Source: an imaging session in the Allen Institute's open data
# When the conditioned neuron falls silent, other cells in motor cortex grow active

A mouse that earns water by firing one cortical neuron sometimes stops succeeding for a minute or two. One might expect its motor cortex to go quiet during such a lapse. In this session, part of it did the opposite. Five of the 27 recorded neurons, mostly quiet while rewards were coming, became about six times more active as the misses accumulated. They also responded more and more strongly to each small movement of the water spout. Three of the five were quiet when there was no task at all, so a lapse was something other than a return to rest.

The neuron that controlled the spout showed no clear sign of learning. It already produced its largest kind of activity before the first trial. Hits and misses came in runs, each accompanied by its own pattern of activity in the local circuit.

## The circuit and the task

Excitatory neurons in layer 2/3 of motor cortex combine input from sensory cortex, thalamus and their own neighbours, and pass the result to the deeper neurons that send commands out of the cortex. A brain-computer interface gives one of these cells, the conditioned neuron, a direct effect on the world. In other work with this task, mice raised that neuron's activity within tens of trials while most surrounding cells changed little (Daie and colleagues, 2026, bioRxiv preprint).

Here, a five-month-old female mouse expressed the calcium indicator GCaMP6s in excitatory neurons. The cells were chosen by the experimenter and lay about 125 µm deep in primary motor cortex, at the top of layer 2/3. Each trial began with the spout withdrawing and a sound cue. The spout then came back in steps of about half a millimetre, faster the further the conditioned neuron brightened above a threshold. About eleven steps within ten seconds made a hit, and a lick then released water. The spout also crept forward about once every three seconds when the neuron was silent. A light flash of about two seconds followed every trial, and the next trial waited until the neuron was below threshold. The task lasted 22 minutes. The same cells were followed for another 21 minutes without it, three minutes before and the rest afterwards, when flashes apparently continued.

Activity is given as ΔF/F, the rise in fluorescence above a cell's own baseline. A nearly silent cell averages 10–20% on this scale. All the measurements below come from this one session in one mouse.

## 1. The circuit alternates between a working pattern and a lapse pattern

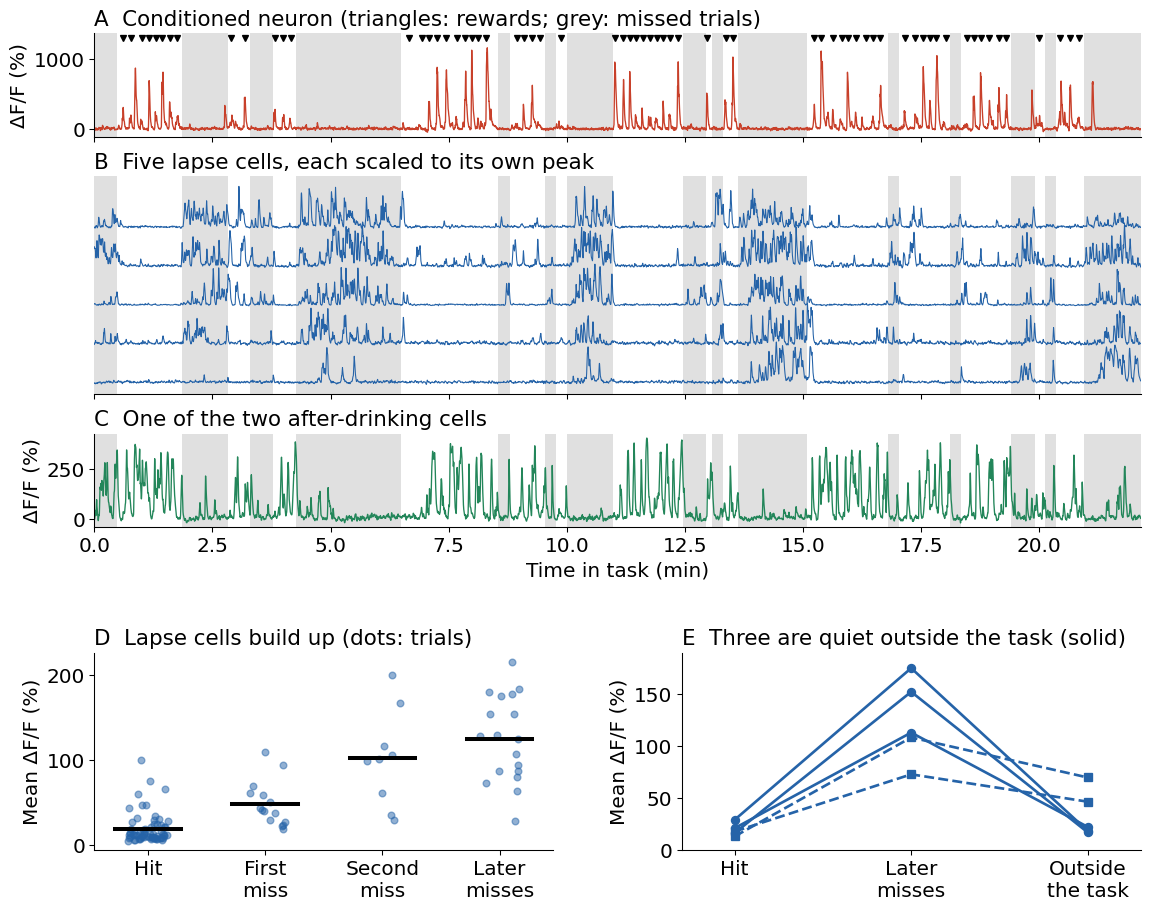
The mouse hit on 66 of 108 trials, and its outcomes came in runs (panel A). A hit was followed by another hit 79% of the time, whereas a miss was followed by a hit only 34% of the time. The outcome switched 28 times, against 51 expected if the same trials had come in random order. Five long lapses, of four to nine trials each, held two-thirds of the misses. The longest lasted a little over two minutes.

Most of the recorded cells followed these runs. Over whole trials, drinking included, nine were more active on hits, among them the conditioned neuron, and eight were more active on misses. For all 17, the difference was larger than any obtained by sliding the sequence of outcomes against the recording. The lapses came and went throughout the session and the cells went in opposite directions, so neither fading fluorescence nor steadily growing satiety explains them.

Mice doing sensory tasks are known to move between engaged and disengaged states that persist over many trials and that track arousal and body movement (Hulsey and colleagues, 2024, Cell Reports). The runs here probably have a similar origin, in a state of the whole animal that this patch of cortex inherits.

## 2. Five cells build up over a lapse and shut off when it ends

Five of the cells that preferred misses did so strongly, by a factor of three to seven (panel B). I will call them lapse cells, as a description and not as a cell type. Their mean activity was 20% on hits, 49% on the first miss of a run, 102% on the second and 124% on later misses (panel D). The build-up therefore took about half a minute, far longer than the indicator needs to follow firing. The end of a lapse was decisive. All eight times that a run of two or more misses gave way to a hit, the group's activity fell, on average from 73% before that trial to 9% in the seconds after the reward.

Failure itself was not required. On the 12 hits that took more than five seconds, the group averaged 62% while the mouse waited and 11% after the reward. These cells may therefore track time spent without bursting or drinking.

The group was reproducible. Choosing the five strongest miss-preferring cells from either half of the session recovered four or all five of the same cells. In the other half, their activity ranked a miss above a hit in 88% or 95% of comparisons.

These cells also shared faster fluctuations. Within missed trials, with slow changes set aside, their median pairwise correlation was 0.23, against 0.05 for all pairs. They were still distinct neurons with their own transients, and one usually joined only from the second miss onward. Each was weakly anticorrelated with the conditioned neuron over the session (−0.12 to −0.19).

One possible mechanism is release from suppression that accompanies movement. There is a precedent in whisker motor cortex, where more than half of layer 2/3 neurons are inhibited while a mouse whisks (Sreenivasan and colleagues, 2016, Neuron). The brain shifted less during misses, a sign of a stiller body, and among misses the lapse cells were most active on the stillest trials (rank correlation −0.42). Yet this coarse measure of movement explains little of the effect: in 29 pairs of trials with equal brain motion, the cells still averaged 84% on misses and 25% on hits. Nothing here shows that the lapse cells and the conditioned neuron inhibit one another. A common input acting on them with opposite signs would be enough.

## 3. A lapse is different from rest, and the circuit still registers the spout

If stillness were the whole explanation, the lapse cells should also be active when the mouse sits with nothing to do. Two of them were, to a degree, averaging 58% outside the task. The other three averaged only 19%, as low as on hits, compared with 147% deep in a lapse (panel E above). Something about the task itself was driving them.

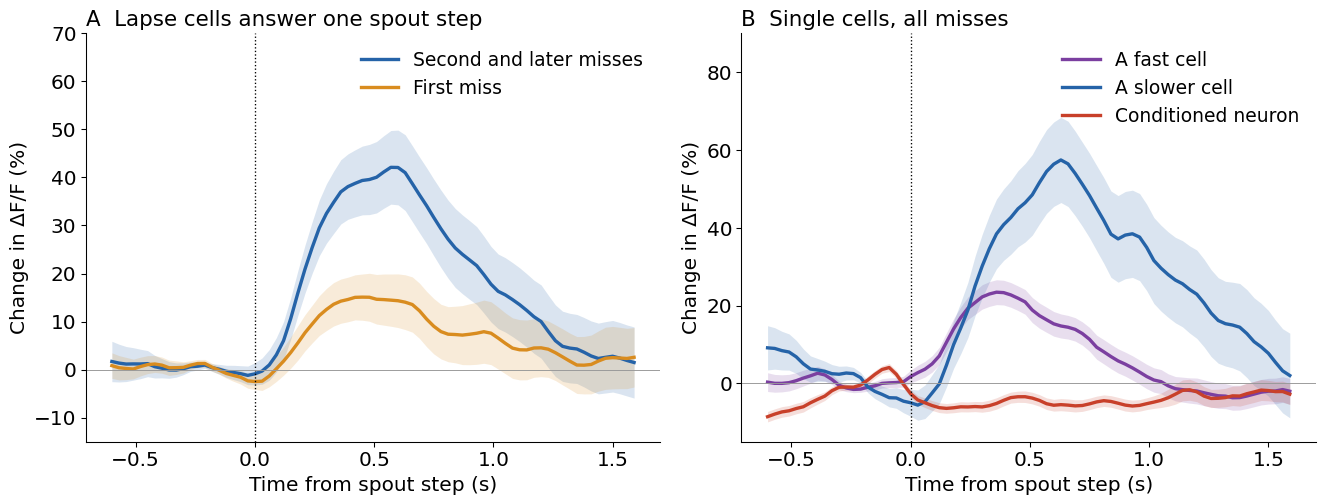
Part of that drive came from the spout. During misses it still made occasional single steps, caused by its slow creep or by small flickers in the conditioned neuron's signal. These 168 isolated steps acted as probes of the circuit. Eighteen of the 27 cells brightened after them, ten by at least 10 percentage points; the smallest responses may include light from surrounding fibres. The three largest belonged to the same three lapse cells that were quiet outside the task.

The response followed the physical step. The lapse cells rose by 43 points after the 49 steps due to creep alone. They did not rise (−1 point) after 72 occasions, mostly between trials, when the conditioned neuron's signal crossed its threshold but the spout stayed put.

The response also grew as the lapse deepened. Averaged over the half second in which it developed, it was 12 points on first misses and 33 points on later ones (panel A; shading shows standard errors, and p = 0.03 comparing trials). Other cells with clear step responses grew much less, from 11 to 16 points, a change within chance. The lapse cells' ongoing activity doubled meanwhile, so some of their growth could come from the indicator, which can give more light per spike in an already active cell.

Cells answered in a loose order. The fastest reached half their peak 0.12–0.18 s after a step and the slowest took about 0.4 s (examples in panel B). The 16 cells that also responded at trial start kept a similar order there (rank correlation 0.57). The conditioned neuron was not excited by single steps. Its small bump comes just before the step, because that bump often triggered it.

The early cells may receive the sound or touch of the spout fairly directly, and the later ones may reflect local spread or a small twitch in reply. Steps are not the whole cause of the lapse activity, however. Later misses contained slightly fewer steps than first misses (5.8 against 6.9). After two or more misses the group also stayed at 122% just before the next trial, when the spout had typically been still for about five seconds, although the flash fell in that gap. My guess is that these cells combine a slow signal of stillness or waiting with input about the spout, and fire most when both are present.

## 4. The conditioned neuron usually bursts early or not at all

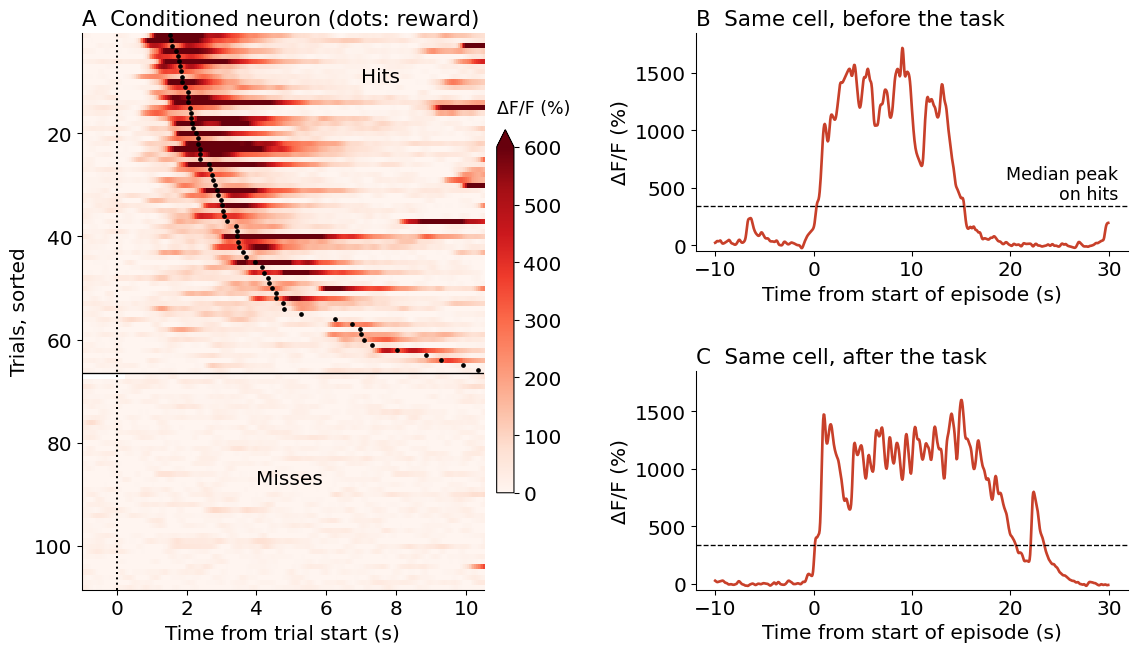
On hits the conditioned neuron reached a median peak of 342%. On misses its median peak was 35%, barely above noise (panel A). Activity passed 100% on 63 of 66 hits and within the allowed time on only one of 42 misses. The rules largely impose this clean split. Creep and flickers supplied a median of six of the eleven steps even on misses, so almost any burst completed the journey. The neuron itself was not all-or-none: its peaks on hits ranged continuously from about 70% to nearly 1,200%, mostly far more than was needed.

The burst passed 100% a median of 1.5 s after the trial began, and did so within three seconds on 55 of the 63 occasions. Reward followed a median of 1.1 s later. The burst preceded the tongue's first contact with the spout, typically by a second, but licks at a spout still out of reach would have gone unrecorded. Burst timing was tied to the task: 59 of 66 distinct large bursts began in the periods when the spout could be moved, which made up about half of the session.

Evidence for learning was weak. Hits rose from 19 to 22 to 25 across successive thirds of the session, but the neuron's threshold was lowered from about 49% to 39% ΔF/F near trial 30, towards the end of the longest lapse. The mouse had already hit on eight of its first ten trials, and it missed the last five. Among hits, neither burst size nor time to reward changed with trial number (rank correlations 0.10 and −0.02). This differs from the average improvement reported by Daie and colleagues, perhaps because an adequate solution was available from the start.

The neuron behaves as though the start of a trial launches a ready-made action in which it takes part. That would explain why most bursts came in the first few seconds.

## 5. The same neuron's largest episodes come outside the task

The conditioned neuron burst about twice as often during the task as outside it, but its two largest episodes earned nothing. About three minutes before the first trial, it stayed above 150% for 16 s and peaked near 1,700%. About two minutes after the last trial, it stayed above that level for 25 s and peaked near 1,600%, rippling about once a second (panels B and C above). Its bursts during the task lasted a median of 2.3 s, never more than 5.1 s, and never exceeded 1,200%. The task may thus have drawn on brief fragments of something the cell could already do.

That something is probably a movement. Early in hit trials the brain shifted sideways by about 1.2 µm, against 0.5 µm in misses, and it moved nearly twice as much as usual during the two long episodes. Its position was read only about once a second, too seldom to say whether movement or burst came first. Displacements this small cannot plausibly multiply a cell's brightness several times over, and half of the largest shifts came with no burst. The neuron seems to accompany some movements and not others. A long, rhythmic episode would fit grooming, but that is a guess, since no video was available to check it.

Four other cells were in the top 7% of their own activity during the five seconds before each of the two long episodes. That fits a sequence of movements with the conditioned neuron coming late in it, though two episodes are thin evidence.

## 6. Two cells mark the end of drinking and carry it into the next trial

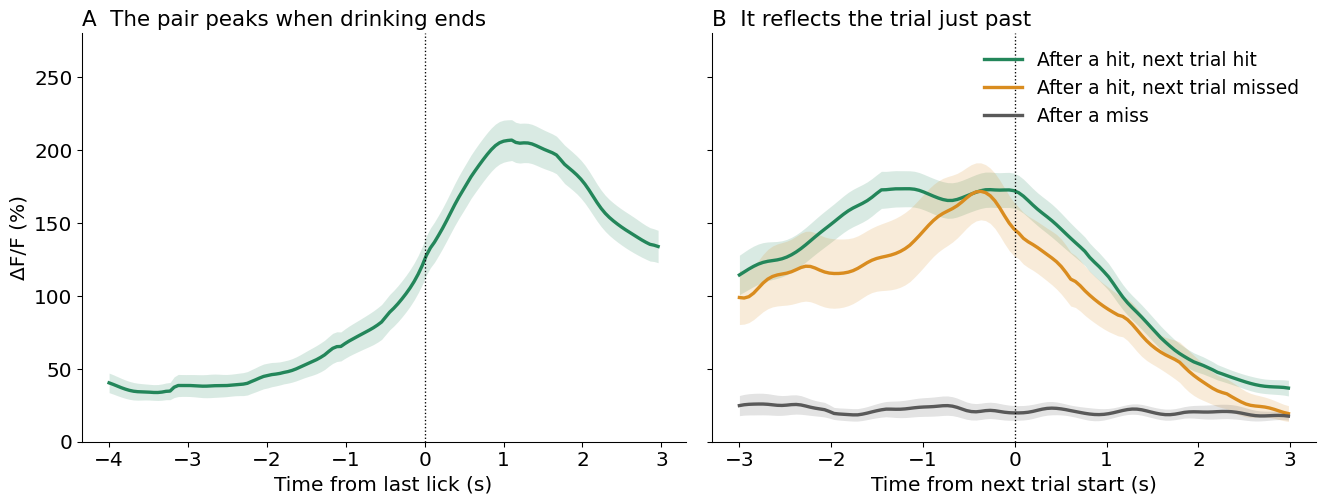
The most tightly correlated pair in the sample (0.64) was active at the other end of a successful trial. The mouse licked for a median of 4.5 s after a reward. These two cells stayed low for much of that time, began to climb in the last second or two, and typically rose fastest within half a second of the final lick. They peaked about a second after it, at roughly 200% (panel A). On 21 of the 66 hits the mouse was still licking when the trial's record closed, but the peak was the same in the 45 bouts that ended by themselves.

Their rise followed the actual end of licking better than a fixed delay from reward. It was twice as large when measured around each trial's own last lick as when bout lengths were swapped between trials (p < 0.01). The light flash often ended at about the same time, but its end did not activate the pair after misses.

Because the next trial came soon afterwards, the pair was still active when it began. In the preceding two seconds it averaged 163% after a hit and 22% after a miss, enough to identify the previous outcome in 96% of comparisons (panel B). The signal then faded within about three seconds.

Activity before a trial can look like preparation or like a memory of reward. Here a simpler source is likely: the swallowing, jaw closure or change of posture that ends a drink, prolonged by the slow indicator. One of the pair also fired during the opening misses, before any water had been earned, so reward is not strictly necessary.

## 7. The circuit gives little warning of a lapse

Activity in the 26 other cells during the two seconds before a trial predicted its outcome fairly well, ranking a coming hit above a coming miss in 72% of held-out comparisons. But knowing only the previous outcome did exactly as well. Among trials that followed a hit, the prediction fell to 51%, which is chance.

The lapse cells were equally quiet before the first miss of a run and before another hit (14% and 13%). The after-drinking pair was only slightly lower before a miss (143% against 168%, not significant), although one of its members showed a nominal difference when taken alone. Recovery may be more visible than failure, but the evidence is fragile. After a miss, activity in the first second of the next trial predicted its outcome in 53–73% of comparisons, depending on exactly how it was measured.

This ordering limits what the lapse cells can be doing. They rise after a burst has already failed to appear, so they are unlikely to start a lapse. They could help to sustain one, or could simply report it. With only 14 transitions from hit to miss, a subtle warning could have gone undetected.

## What this session suggests

Neurons at the top of motor cortex took turns on two timescales. Within a successful trial, cells responding to its start were followed by the conditioned neuron and then by the pair that marked the end of drinking. Across minutes, this cycle alternated with a second pattern, in which a different group was persistently active and increasingly responsive to the spout. That is the observation, in a small and hand-picked sample whose proportions should not be extended to the whole layer.

The interpretation is that the mouse succeeded by making a familiar movement at the right moment, and that lapses were periods when it stopped making that movement while the task continued to reach its cortex. If so, video should show the same action during the task bursts and the long spontaneous episodes. Moving the spout for a still mouse outside the task should also wake the three lapse cells that otherwise stayed quiet there.

